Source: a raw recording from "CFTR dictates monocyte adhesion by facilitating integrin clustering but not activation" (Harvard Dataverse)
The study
The authors ask how CFTR, the channel mutated in cystic fibrosis, bears on monocyte adhesion. The flow-chamber recordings come from three experiment days, with or without the chemokine CCL2 and with 0, 10 or 50 µM CFTR inhibitor.

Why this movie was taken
It is one of several fields recorded on 2022-09-08 without CCL2 (inferred from the folder label) and with 50 µM CFTR inhibitor (compound and timing not recorded). 'Rolling' names the assay, not what each cell does. The paper describes a chamber coated with P-selectin and ICAM-1; the monocytes' source is not recorded for this assay. Greyscale is transmitted light with DIC-like relief, without fluorescence, so integrins cannot be seen. Dark bands at top or bottom appear to be channel walls. Flow runs right to left (inferred). 512 x 512 px, about 0.97 µm per pixel (inferred). Every third raw frame is shown: 200 frames, 0.3 s apart, 0 to 59.7 s, so faster motion may be missed. No registration or shading correction. Shear stress and time since flow began are unknown; cell density differs between fields.

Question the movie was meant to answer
How do monocytes move or stay on the coated surface under flow in this condition?

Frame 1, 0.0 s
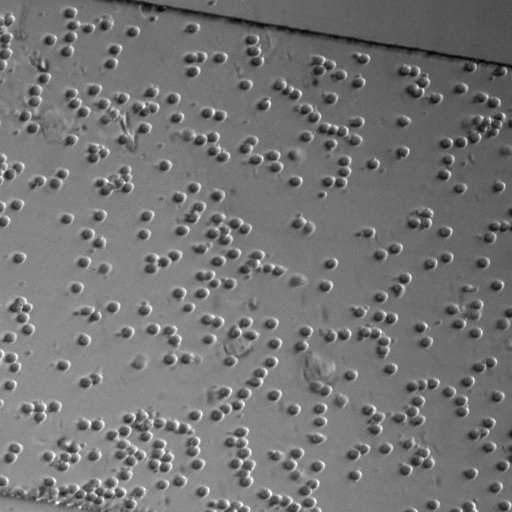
Monocytes are being carried over a chamber floor coated with P-selectin and ICAM-1, a reduced version of inflamed vessel wall. In other work, PSGL-1 on the monocyte forms fast, short-lived bonds with P-selectin, so a cell tethers and rolls as bonds break at its rear and form at its front. β2 integrins such as LFA-1 can then switch to a high-affinity state and hold ICAM-1 firmly. A chemokine usually speeds this switch, but in neutrophils P-selectin alone can activate β2 integrins within a minute or two (PMC9692129). Here CCL2 is absent and CFTR, an anion channel, is exposed to 50 µM inhibitor, so the test is whether cells roll, arrest or detach without that chemokine cue; some integrin-dependent arrest would still be possible.

The floor already carries nearly 400 monocytes, so accumulation began before recording. Most are round, about 12 µm across and sharply focused in one plane, consistent with cells at the surface that have not spread. Many sit singly, but others form short chains and clusters, perhaps because held cells catch passing ones or slow the flow behind them. A few cells carry small protrusions or attached particles, possibly blebs or platelets, and a few look faint and blurred, either flattened on the floor or off the focal plane. A single frame cannot separate rolling from arrest; displacement over the coming seconds will.

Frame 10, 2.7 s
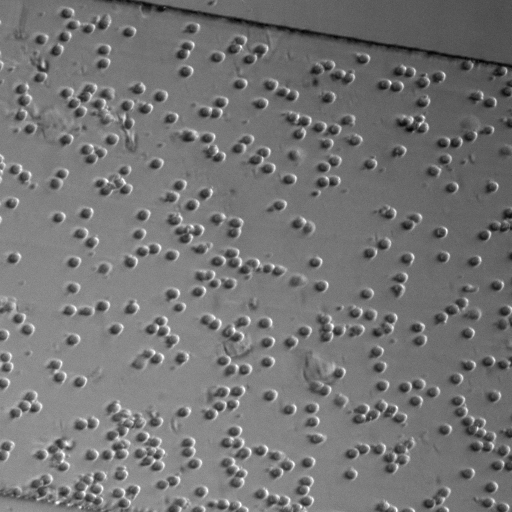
Most monocytes are rolling, not arrested. Single cells creep downstream (leftward) while the channel wall and surface-bound debris stay still, so this is not stage drift. Many move about 3-15 µm in 2.7 s, roughly 1-6 µm/s, far too slow for free flow. This fits P-selectin bonds repeatedly forming and breaking, although PSGL-1 itself is not visible. Some cells barely move, including a pair mid-field and several in a nearby chain. They may have more bonds, or integrin holding ICAM-1, but a few seconds cannot distinguish arrest from a pause.

Speeds differ even between neighbours, so groups reshape. Near the large debris, part of a chain breaks up amid a blurred, fast-moving cell or cells at about 1.2 s, and a cluster forms just downstream by 1.8 s. Another cluster grows on the upstream side as cells arrive and slow. Collisions may break bonds in one place and aid capture in another. Without a matched control, none of this can be attributed to CFTR inhibition.

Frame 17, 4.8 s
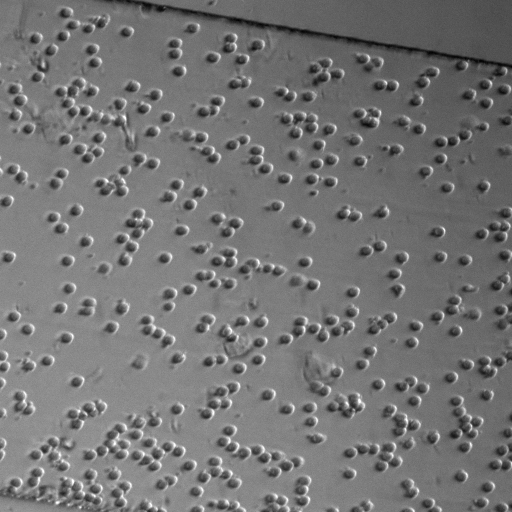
Monocytes are still mostly rolling, but movement is uneven: slow creeping is punctuated by fast group slips. A cluster just downstream of mid-field creeps about 10-15 µm until 3.6 s, then smears and by 4.2 s has jumped roughly 30 µm more and slowed again among slower cells. Similar slips build a cluster near the lower wall and, between about 4.2 and 4.8 s, another just upstream of the large debris. Probably a grouped cell feels extra drag or knocks, its few P-selectin bonds fail together, and new bonds or slower neighbours catch it.

Capture is reversible: a touching pair creeps onto a blurred, motionless cell, itself blurs by 3.6 s and is gone by 3.9 s, probably lifted into faster flow.

That cell and several other blurred ones have not moved, so they are attached, perhaps flattened, rather than drifting above the surface. The mid-field pair and nearby chain also hold, which strengthens the case for arrest, though integrin involvement remains unproven.

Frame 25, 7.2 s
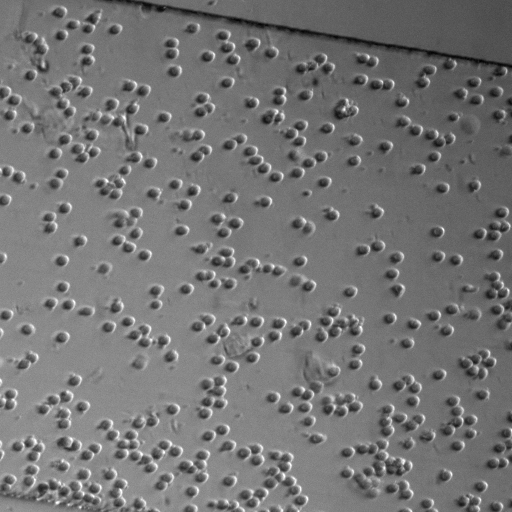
Loose groups of monocytes are joining, jamming and breaking apart on the surface. Near the lower wall, a partly blurred clump appears by 5.7 s, slides about 20 µm in 0.3 s and packs among slower cells as a dozen or so. It holds until about 6.9 s, then some cells blur at its downstream side by 7.2 s while others remain. The clump probably experienced more drag than its surface bonds could bear, until slower cells caught it; cell-cell P-selectin or platelet bridges are possible, but unseen. A tight cluster near the upper wall also slips about 15 µm or more between 6.3 and 6.9 s.

Single bonds show the same unevenness. A touching pair splits by 5.1 s: one monocyte jumps roughly 9 µm and resumes creeping, while its partner stays put. Neighbours in nearly identical flow thus differ in adhesion, probably in bond number or integrin state. The mid-field pair and nearby chain still hold, so a stable minority persists among mostly rolling cells.

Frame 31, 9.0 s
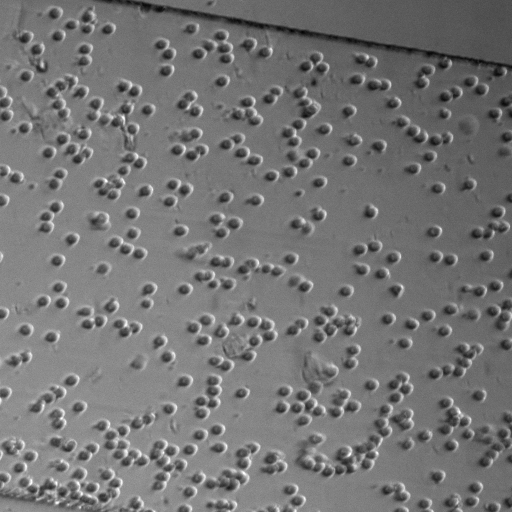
Unequal adhesion within groups of monocytes is now drawing clumps into strings. Near the lower wall, the clump packs tightly by 8.1 s, then from 8.4 s its downstream end runs ahead while the upstream cells lag. By 9.0 s it is a curved string of about 20 cells whose front has gone roughly 20 µm and blurred, as if cells there are riding over others or lifting off. A rosette farther upstream opens into a diagonal chain even faster, within about 0.3-0.6 s. Cells with more P-selectin bonds probably act as brakes while weaker ones slip. Neighbours staying in contact as the groups stretch makes cell-cell bridging more plausible, but crowding could do the same.

Near the upper wall, a tight cluster slides about 30 µm and stops among slower cells. Many single cells meanwhile creep about 1-5 µm, typical of rolling. The mid-field pair and nearby chain move only as far as the channel wall and debris do, because the whole field shifts 1-2 µm at the end of this interval; they still hold.

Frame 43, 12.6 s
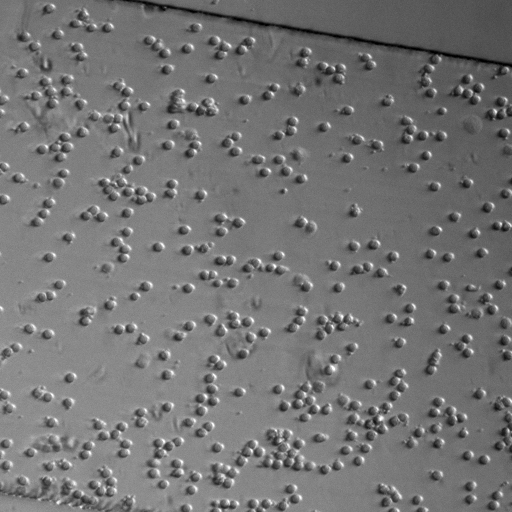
Grouped monocytes keep slipping and being recaptured. Near the lower wall, the curved string's leading cells pile into a compact pack by about 10.2 s; the pack then largely holds while its upstream tail thins. An upstream clump sheds several cells after 11.4 s, which slide about 50 µm and lodge against that tail by 12.6 s. Slower adherent cells probably catch those whose P-selectin bonds have failed. Near the upper wall, a cluster slides about 70 µm into another by 10.8 s; the merged pack creeps for about a second, then smears and divides, its front part ending some 50 µm on by 12.6 s. That suggests successive failure and renewal of bonds.

Cell contacts also break: a diagonal chain upstream of the large debris splits between 10.8 and 11.4 s, so any bridges there are weak or absent.

Relative to fixed debris, many single cells creep about 3-15 µm, whereas the mid-field pair and nearby chain do not measurably move, favouring arrest. Small surface bumps emerge as focus changes, so they need not be new blebs or platelets.

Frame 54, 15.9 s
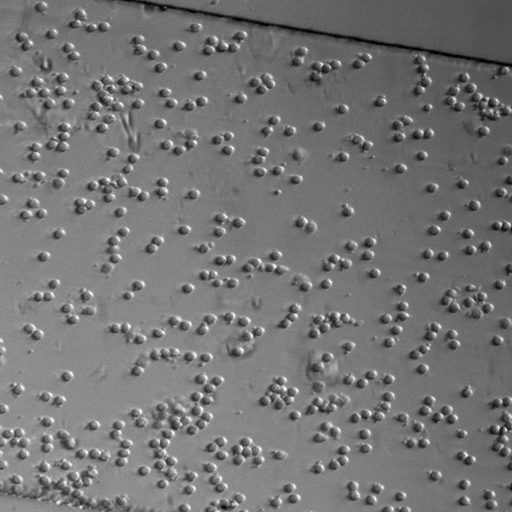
Large groups of monocytes slip, divide and stall, while cells that stay put beside them act as anchors. The compact pack near the lower wall yields after about 13.2 s: its front part slides roughly 50 µm by 14.4 s, slows upstream of a slowly creeping chain, then slips again and blurs as it presses past. By 15.9 s it has gone about 100 µm in all, and the chain looks longer, so some cells were probably caught there. The rear part is left behind, creeping only a few µm as a rosette. Since one pack split this way, its cells were not rigidly tied; those at the back probably held more P-selectin bonds.

Beside the large debris, loose cells slide about 20 µm, pack into another rosette by 14.7 s and nearly stop. Near the upper wall, a cluster travels about 60 µm into slower cells.

The mid-field pair and nearby chain again do not measurably move, further favouring arrest; whether integrin or dense P-selectin bonding holds them remains open.

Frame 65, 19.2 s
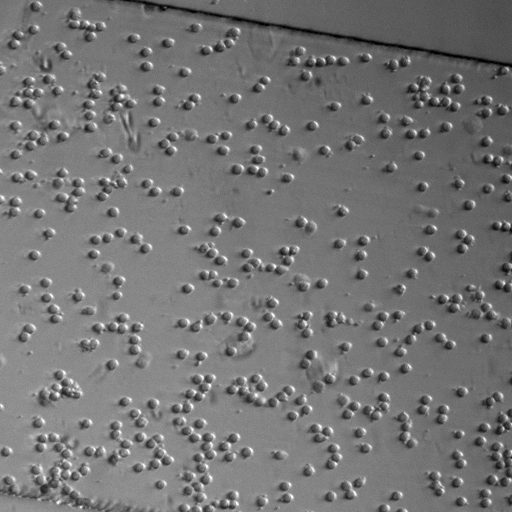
Slower monocytes act as obstacles, braking slipping neighbours for a time. Several cells slide roughly 30 µm within 0.3 s by 16.2 s, brake beside a flattened cell just upstream of the mid-field chain, and then creep another 15 µm or so toward the chain by 19.2 s. Many other cells around that chain and pair also keep their positions, but so do others scattered over the whole field: roughly one cell in six shifts by less than about 1 µm in this interval. A local patch of denser coating therefore cannot explain all of the stable minority; firmer integrin adhesion or many P-selectin bonds on individual cells could.

Weaker groups still slip. The pack near the lower wall slides about 35 µm at a fairly steady pace until 17.4 s, jumps about 60 µm by 18.0 s, sheds a few cells and nearly stops, as if many P-selectin bonds failed together and then re-formed. The rosette beside the large debris is struck from upstream by another sliding group, packs tighter by 17.1 s and then opens into a string. Collisions therefore both capture and loosen cells. Single cells elsewhere mostly continue rolling slowly.

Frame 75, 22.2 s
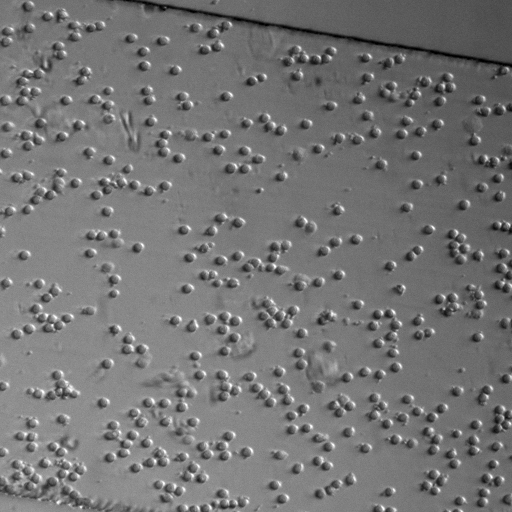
Slipping monocytes keep regrouping around slower neighbours, while weakly held members peel away. Just downstream of the lower-mid field, several cells slide about 55 µm, mostly by 20.7 s, then lodge against a slowly creeping chain. A nearby trio shows the contrast cell by cell: two monocytes move off about 20 µm, while a blurred partner stays exactly in place, probably flattened and held by many more bonds. Upstream of the large debris, two short chains join by 20.1 s into an arc that then only creeps.

In the lower field, cells pack tightly by 21.6 s, but by 22.2 s the leading ones have blurred and run ahead of those left behind. Crowding therefore does not secure adhesion; it may concentrate drag until P-selectin bonds fail together.

The mid-field pair and chain still hold, but a cell beside them has left and others creep about 8 µm. Their patch is thus mixed, favouring differences between cells over uniformly denser coating.

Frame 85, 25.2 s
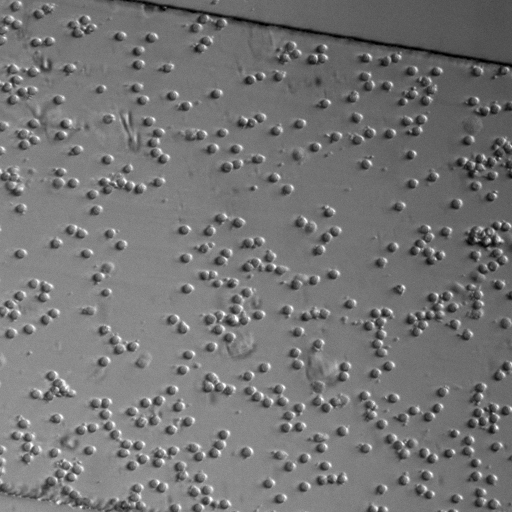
Groups of monocytes keep arriving from upstream and jamming against slower cells, so clumps form at the upstream edge as others break up. A loose clump there opens after moving about 30 µm, and a dozen or so cells pack behind it by 24.6 s. Just downstream, another group enters after about 23.1 s, slides roughly 30 µm in 0.6 s and lodges against slower cells; by 25.2 s they stretch together into a string, probably as weaker P-selectin bonds yield first.

Not every stop needs stronger adhesion: one cell rolls about 20 µm to the large debris, joins another there, and the pair then stays put from 24.3 s, probably blocked mechanically.

The mid-field pair and chain still hold, although two cells beside the chain leave together, moving about 25 µm. That again favours cell-to-cell differences within a shared patch; integrin involvement remains unproven.

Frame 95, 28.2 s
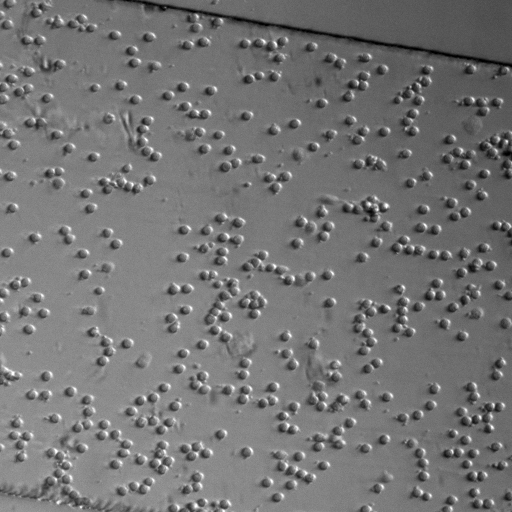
A collision between groups of monocytes shows capture and release in one sequence. A dense clump near the upstream edge slides into a loose group by about 26.1 s, and by 26.7 s they pack into some two dozen cells. The join does not last: from 27.3 s a compact front runs ahead, reaching about 110 µm from the original clump's position by 28.2 s, while a chain and scattered singles lag behind. A smeared cell at its leading edge is probably coming loose. The struck cells slowed the clump but did not stop it, probably because the added push overloaded the weaker P-selectin bonds; which cells entered the leading pack cannot be traced.

Near the large debris, a trio slips, picks up other cells into a rosette by 26.1 s, and travels about 60 µm to lodge beside cells downstream.

The mid-field pair and the core of its chain still hold, while the chain's upstream cells creep about 5 µm, so touching a held cell does not ensure arrest.

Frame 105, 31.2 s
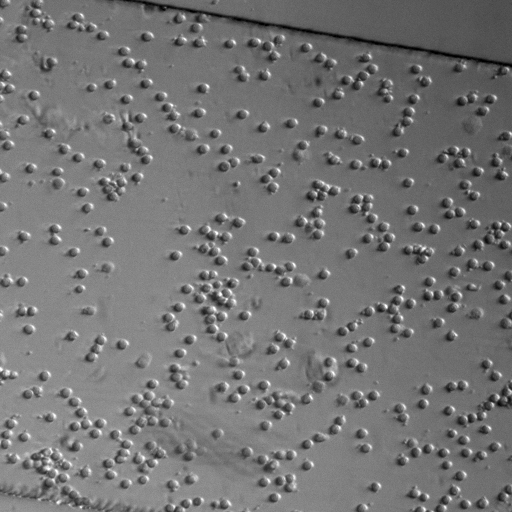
Slipping groups of monocytes end in two ways here: caught by slower cells, or lost from view. Mid-field, a rosette loosens after 28.8 s and joins a slowly creeping chain as a loose group by 29.7 s. Its cells then slip about 20-25 µm after 30.6 s and pack tightly. The faint patch they uncover is a fixed mark on the floor that was there before the rosette arrived; whether it helped hold them is unknown. By contrast, a dense clump at the upstream edge slides about 40 µm, blurs by 29.7 s and is gone by 30.0 s with no matching pack downstream, so many of its cells probably lifted into faster flow.

Near the lower wall, a smeared group slides roughly 50 µm after 30.3 s and jams into an existing chain. At 31.2 s a streaked, out-of-focus mass covers a four-cell rosette upstream; whether it dislodges or merely obscures them is unclear.

The mid-field pair still holds, so its adhesion outlasts repeated disruption nearby.

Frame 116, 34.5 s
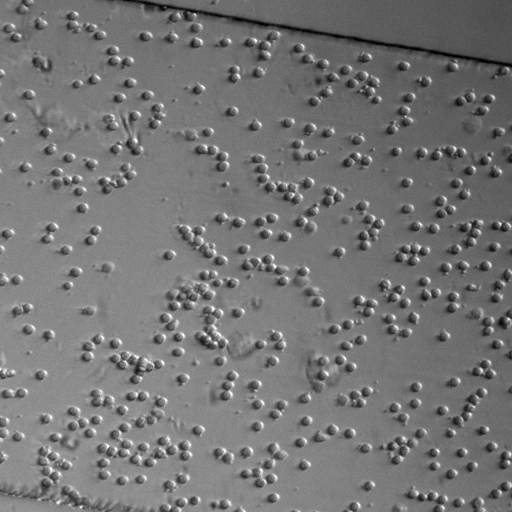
The out-of-focus mass near the lower wall clears by 31.8 s and the rosette beneath is still attached, so it was obscured rather than dislodged.

Collisions again drive both capture and release. A clump of about ten monocytes slides roughly 50 µm in 0.6 s and slows to a creep by 33.0 s as it nears a slower group. After contact at 33.3 s, the joined cells slip together about 30 µm, pile tightly, then open into a string by 34.5 s. The slower cells were probably pushed beyond what their P-selectin bonds could bear, and new bonds slowed the whole group.

Another group arrives smeared across a large debris patch at 33.3 s, then jams against the lower end of the mid-field cluster, showing that fast-moving cells can be recaptured within about a second. That cluster's upper part slips roughly 15-20 µm after 33.9 s while cells in its lower tail stay, probably held by more bonds. The mid-field pair still shows no clear displacement.

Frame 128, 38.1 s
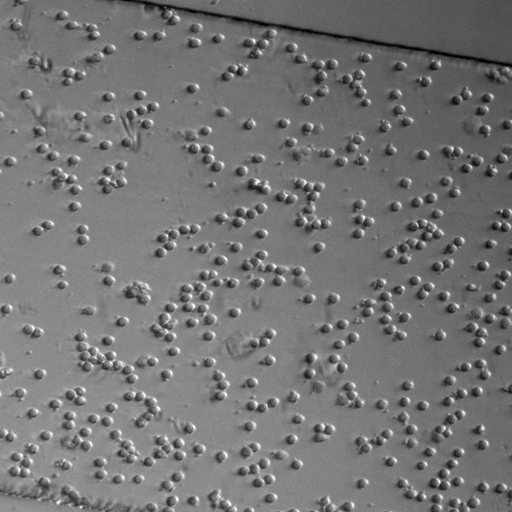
Monocytes that had been resisting a slip now give way, so their hold was temporary. The lower tail of the cluster, described earlier as staying while its upper part moved, piles up and shifts roughly 40 µm downstream, probably as P-selectin bonds fail under load passed on by crowding neighbours.

The upper part first stretches into a string by 36.3 s. Its leading cell then breaks away, smears at 36.9 s and stops about 20 µm on, beside a blurred stationary cell. After 37.5 s the next several cells slip about 15 µm and bunch into a rosette, leaving the rear behind. Release thus starts at the exposed front, and contact between cells does not prevent it.

In the lower downstream field, a chain slides onto slower cells by 36.3 s and then creeps only a few µm, uncovering the same blurred, unmoved cell that a rolling pair crossed in the first seconds. That cell, probably flattened, stays attached while its neighbours slip.

The mid-field pair still holds, favouring stable adhesion in that minority.

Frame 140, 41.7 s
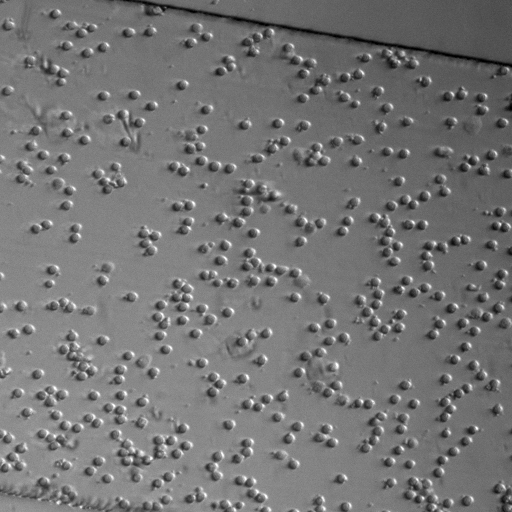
The rosette that had just slipped free now lets go almost completely. After 38.7 s it smears, runs roughly 100 µm in 0.6 s and leaves the field at its downstream edge by 39.6 s. One former member is left behind, rolling at about 3-4 µm/s throughout, so it probably held more P-selectin bonds than its partners.

A separate group of a few cells, from the front of the tail that had piled up beside it, slides roughly 50 µm between 39.3 and 39.9 s, slows beside a blurred stationary cell, then creeps only about 10-15 µm. Its abrupt braking suggests re-formed bonds, perhaps helped by the held cell.

Near the upper wall, a clump holds until about 40.2 s, smears, and by 41.1 s is a pack about 70 µm downstream that then slows and loosens. In the lower field a string instead draws into a compact pack as its upstream end catches up with slower leaders.

The core of the mid-field chain and several cells beside it do not measurably move, so the firmly held minority persists.

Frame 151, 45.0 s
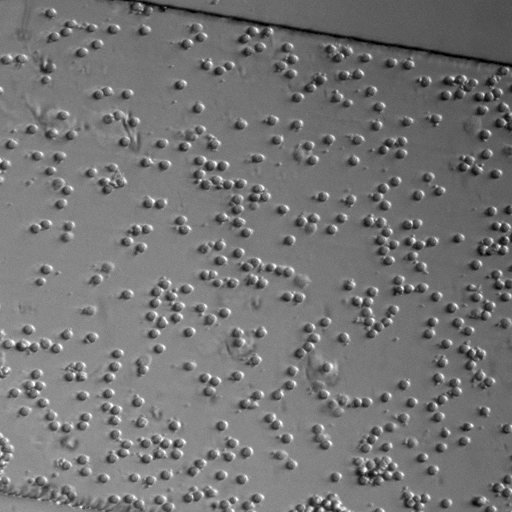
Weakly held monocytes keep leaving groups while better-held members stay. In the lower downstream field, a clump of about a dozen packs tightly by 42.9 s and divides after 43.2 s. Its front smears, slides roughly 40 µm and is a creeping string by 44.4 s; the rear rosette shifts only a few µm. The leading cells' P-selectin bonds probably failed first, then re-formed as the string slowed.

Nearby, a trio blurs at 43.8 s and is gone by 44.4 s, yet a monocyte just upstream of it has not moved. That contrast in nearly the same flow again points to differences in adhesion between cells.

Near the lower wall, a group from upstream apparently joins a slow clump by 43.8 s; the enlarged pack then slips about 40 µm and slows, as if the collision overloaded its bonds.

The mid-field chain's core still holds while its upstream cells creep 8-10 µm, so arrest remains a property of individual cells.

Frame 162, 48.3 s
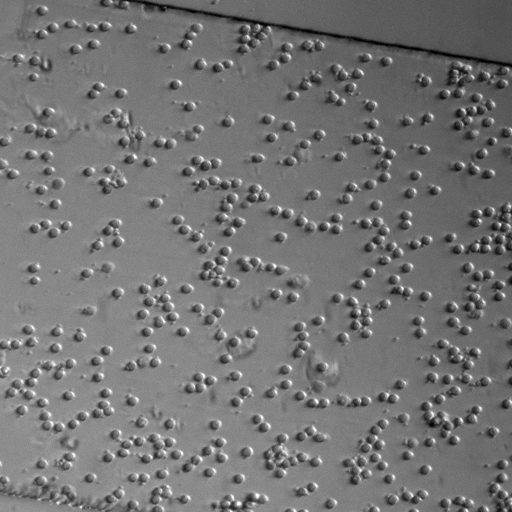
Clump slipping here alternates with partial braking. A clump of more than a dozen monocytes in the lower field slides about 20 µm by 45.6 s, creeps on packed together, then divides: between 46.5 and 46.8 s its front part jumps roughly 45 µm and slows again as a smaller rosette with a loose tail, while about half a dozen cells of its rear stay within a few µm of where they were. P-selectin bonds probably failed collectively at the exposed front and held longer at the rear. Beside it, at the edge of the field, another dense clump leaves within 0.3 s by 45.9 s.

Crowding is not required for a slip. A single cell with small protrusions rolls at about 8 µm/s, jumps roughly 16 µm in 0.3 s by 47.1 s, slows, and overlaps a blurred, unmoved cell by 48.3 s. Loss of its last few bonds would explain this without a neighbour's push.

Farther upstream, a group arrives smeared at about 46.5 s and brakes among slower cells, while a V-shaped chain closes into a rosette. The mid-field pair and chain core still hold, so firm adhesion persists beside this unstable rolling.

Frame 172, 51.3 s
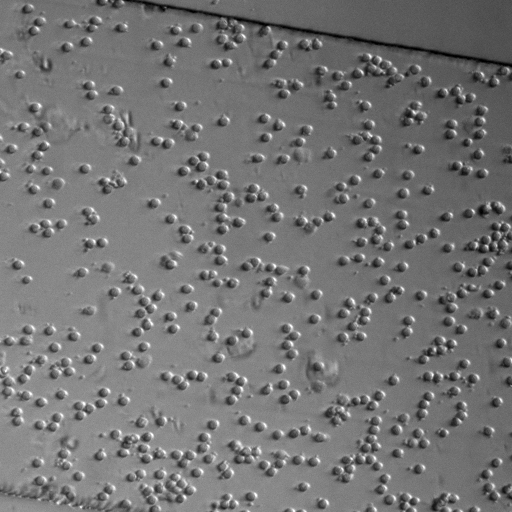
Clumped monocytes again yield as a group, and slower cells only sort them. In the lower upstream field, a clump creeps about 10 µm by 49.2 s, then draws out with its compact front leading. That front smears, runs roughly 50 µm between 49.8 and 50.4 s, and brakes beside a blurred, unmoved cell as a tight rosette. From 50.7 s it creeps only about 4 µm, while several cells are left in a chain behind. Weaker P-selectin bonds probably failed first; new bonds, perhaps helped by that obstacle, then stopped the rosette.

Near the upper wall, another cluster smears at 49.2 s and slides about 70 µm, apparently joining slower cells in a string.

Contact with a held cell need not capture: the monocyte with protrusions appears to leave the blurred cell it overlapped by 48.9 s and resumes rolling at about 7 µm/s, while the blurred one stays. The mid-field pair and chain core still hold.

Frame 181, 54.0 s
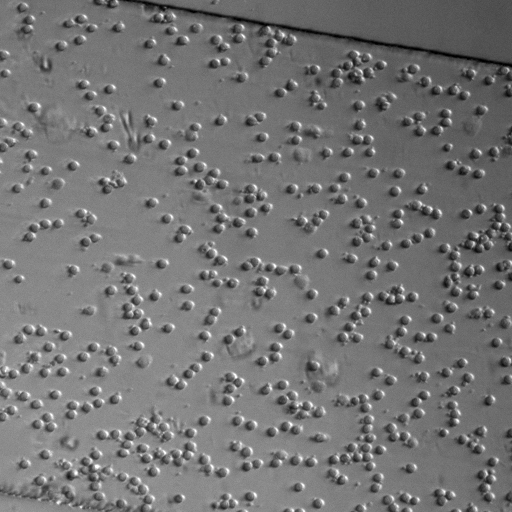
Upstream of the large debris, slower rolling monocytes catch part of a clump that gives way. The clump loosens by 52.2 s, slides roughly 25 µm by 52.8 s and lodges against a slowly creeping pair. Together they form an L-shaped chain that then advances only a few µm, while two cells trail behind. A second group arrives smeared at 53.1 s and brakes beside another slow pair, packing into a rosette by 54.0 s. Renewed P-selectin bonding probably completes both stops.

Recapture does not need a full collision. The rosette next to the debris jumps about 20 µm in 0.3 s by 51.6 s, then slows to roughly 6 µm/s and opens into a loose string only as it nears slower cells, so bonds probably re-formed first.

Near the lower wall, a clump smears at 52.2 s and leaves its site; loose cells up to 80 µm downstream may be its members. The mid-field pair and chain core still hold as one cell creeps about 9 µm to join them, so the stable minority persists, its integrin involvement still unproven.

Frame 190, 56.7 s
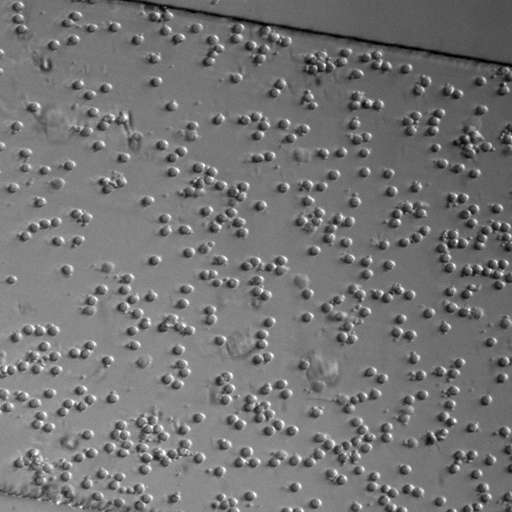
Monocytes that pull free in a group can overrun slower cells without carrying them along. Upstream of the large debris, a chain draws together by 54.9 s, and its lower clump is gone by 55.2 s. Smears then cross downstream, briefly blurring a slow pair that is still attached by 55.8 s. The clump probably becomes the loose group that brakes beyond the next debris patch by 56.7 s, roughly 200 µm from its origin, although individual cells cannot be traced. Packing may have concentrated drag until P-selectin bonds failed together. The upper cells of the same chain only creep.

A nearby rosette gives way more gradually: it opens from its front by 55.8 s, and its leading cells overlap a slower diagonal chain by 56.7 s. Near the upper wall, a cluster advances about 35 µm without one abrupt jump, so groups also roll fairly steadily.

The mid-field pair and chain core still hold as upstream cells bunch against them.

